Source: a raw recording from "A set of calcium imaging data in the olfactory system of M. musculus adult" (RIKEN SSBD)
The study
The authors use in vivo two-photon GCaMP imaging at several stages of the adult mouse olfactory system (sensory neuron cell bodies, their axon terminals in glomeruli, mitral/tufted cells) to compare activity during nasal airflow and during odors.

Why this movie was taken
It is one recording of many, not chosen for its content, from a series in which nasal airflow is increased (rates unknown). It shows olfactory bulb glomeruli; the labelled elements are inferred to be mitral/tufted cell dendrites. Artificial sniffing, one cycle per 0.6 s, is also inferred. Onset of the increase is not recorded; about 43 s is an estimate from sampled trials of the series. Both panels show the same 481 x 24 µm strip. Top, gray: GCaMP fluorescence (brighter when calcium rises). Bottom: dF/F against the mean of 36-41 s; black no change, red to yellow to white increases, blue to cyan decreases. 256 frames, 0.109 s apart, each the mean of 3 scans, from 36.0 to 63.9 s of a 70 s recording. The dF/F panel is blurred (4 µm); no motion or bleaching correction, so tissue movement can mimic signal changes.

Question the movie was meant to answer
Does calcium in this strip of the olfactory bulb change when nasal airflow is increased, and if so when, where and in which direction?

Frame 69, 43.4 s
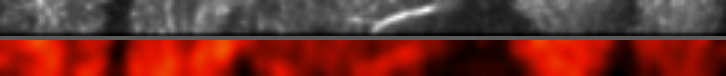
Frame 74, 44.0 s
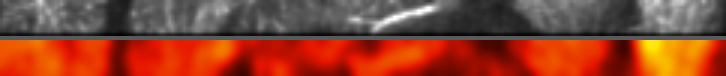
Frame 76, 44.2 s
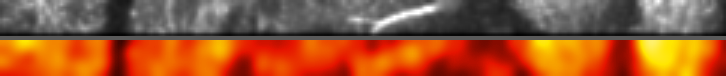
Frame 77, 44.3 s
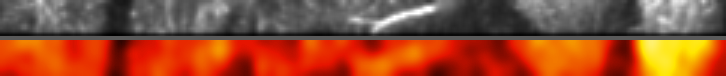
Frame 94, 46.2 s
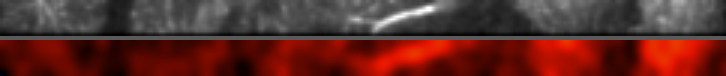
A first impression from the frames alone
The strongest first responder becomes the weakest rhythmic follower, and the two ends swap rank. Seen: the outermost patch peaks highest (about 76% at 44.3 s), falls to 59, 41 and 27% over the next cycles, and after about 56 s stays 4-11% below baseline with swings of only about 3 points, roughly half its earlier rhythm. The far-end patch starts lower but keeps strong bursts to 55.5 s and recovers to baseline first. Known: transmitter release from sensory axons is under presynaptic inhibition and receptor neurons adapt. Inference: strong initial drive may cause deeper adaptation or presynaptic depression here, or the glomeruli may receive two kinds of airflow input, transient and sustained.

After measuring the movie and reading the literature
Biggest airflow responder was already a weak follower
When nasal airflow presumably rose, one of six regions in a strip of mouse olfactory bulb gave the largest calcium burst and later the weakest sniff-like rhythm, but it was already among the three weakest rhythmic regions beforehand, so in this single trial the burst did not turn a strong follower into a weak one.

What is missing comes first: there is one trial of one animal, with no flow trace, no repeat and no drug. Repeatability and mechanism are untested, and everything below concerns six regions of one strip.

All six rise together at about 43.4 s. The right-edge patch (R) climbs highest, 78% at 44.3 s, and falls to about 14% within seven sniff cycles. The left patch (L) peaks at 52%, settles near 15% and exceeds R after about four seconds. The first reader's numbers are accurate, and the gray panel gives the same order for these peaks. Frames are all unique, R is unsaturated and shifts by at most 0.12 pixel between epochs.

The claimed transformation does not hold. Before onset R already had one of the three weakest 0.6 s rhythms of six (5.3 points, against 13.4 in L), tied with R1 and Mid; I cannot say it was the very weakest (51% of resamples). Rhythm order before and after is similar (rho 1.0, resampled 0.71-1.0), and R's lag stays near 110-120 ms throughout. While flow was presumably raised R's rhythm did not fall (1.54 times baseline, 1.05-2.68), contrary to depression by the burst. Burst size predicts neither undershoot nor sustained fraction. L ranks third in peak, so the 'swap' is a crossing of two chosen traces.

One part survives. After the response R's rhythm is the weakest of six in 99% of resamples and is 0.37 of its starting size (0.22-0.66), while L keeps about 0.84. Against making much of this: R1 (0.58) is not clearly different, and the relation to burst size is not significant and absent in the bins outside the right-hand regions. Averaging over three scans damps all regions alike, and normalisation cancels in the ratio. Lower flow, a threshold or axial drift after 56 s are not excluded.

The best account, inferred, is that regions have individual airflow profiles plus ordinary adaptation. A slow-filter explanation of R failed outside the burst.

Much of this is known. The nearest paper opened, PMC8059884, reports adapting and sustained glomerular patterns that reorder over repeated odour inhalations, with stronger adaptation in strong responders. The probable source, Iwata et al. 2017, was not opened; later papers describe glomerulus-specific oscillations, stable phase and flow-dependent amplitudes. What remains new is R's extra rhythm loss, one region in one trial. Repeats with the flow trace would decide it.

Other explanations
1. Burst-dependent adaptation or presynaptic depression (first reader). For: the largest burst has the largest rhythm loss; peak vs post/pre rho -0.66, p = 0.16, n = 6; -0.44 over 29 bins. Against: resampled rho -0.83 to +0.14; in the 21 bins left of x = 500 rho is 0.0, so the relation rests on R and R1 alone. R's rhythm rose during the response. Peak is unrelated to undershoot (rho -0.03) or sustained/peak (rho -0.20). The needed tests (GABA-B block, terminals against dendrites, flow series) cannot be run. About 15%.
2. Two inputs, transient and sustained. For: sustained/peak dend 0.35 and L 0.28, against R 0.11 and M1 0.10. Against: a range over six regions, and M1, strongly rhythmic, is as transient as R. About 10%.
3. Threshold effect: after 56 s flow or excitability is lower and the weakly driven right-hand regions drop proportionally more (post/mid R 0.23, R1 0.32, others 0.55-0.69). Against: Mid, equally weak before, keeps 0.76. Flow is unrecorded. About 15% as the main account.
4. Motion, focus, bleaching or edge artefact. Lateral shift is tiny, texture retained, all frames unique. The late negative level may be partly bleaching or drift. About 5%.
5. Contaminant odour in the air: no odour record, cannot be tested. Likelihoods are judgements.

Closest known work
Nearest opened: PMC8059884 (passages). Glutamate signals onto mitral/tufted dendrites, matched by calcium, show adapting, sustained, facilitating and suppressive patterns over repeated inhalations; higher concentration gives stronger adaptation in strongly responsive glomeruli and recruitment in weak ones, so relative patterns change from the initial one. Same: glomerular rank changes over sniffs. Differs: odour, not airflow alone; no rhythm compared before and after. Left as new: only R's extra rhythm loss after an airflow burst, one region in one trial.
PMC12506969 (passages): airflow discrimination; summarises Iwata 2017 on phase and amplitude. Differs: interneuron imaging and behaviour.
PMC13116878 (passages): glomerulus-specific basal map affected by nasal airflow. Differs: no sniff cycles.
PMC3027679 (passages): imposed flow in rats; odourless air gives a slow rhythm, flow does not change slow LFP without odour. Differs: electrophysiology.
PMC7378796 (passages): sniff-locking and calcium delay. Differs: no flow step.
PMC3398873 (passages): flow and frequency effects on odour maps. Differs: odour.
PMC6597857, PMC8578712: abstract openings only.

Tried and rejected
- First registration run failed on a library argument; repeated in a check, whose final lines were cut off; the cut frame-duplicate check and bin statistics were rerun in a check.
- Saturation, lateral motion, repeated frames: rejected.
- Low-pass filtering as an account of R: L gives at best 83%, R1 96%, but fits fail outside the burst.
- Peak predicting rhythm, undershoot or sustained fraction over six regions: no significant relation.
- R clearly weakest before onset: rejected; tied with R1 and Mid.
- Positive control: the same lock-in finds L and M1 rhythms (13 points against 0.7-0.9 background) and still detects R afterwards (1.9 against 0.23).

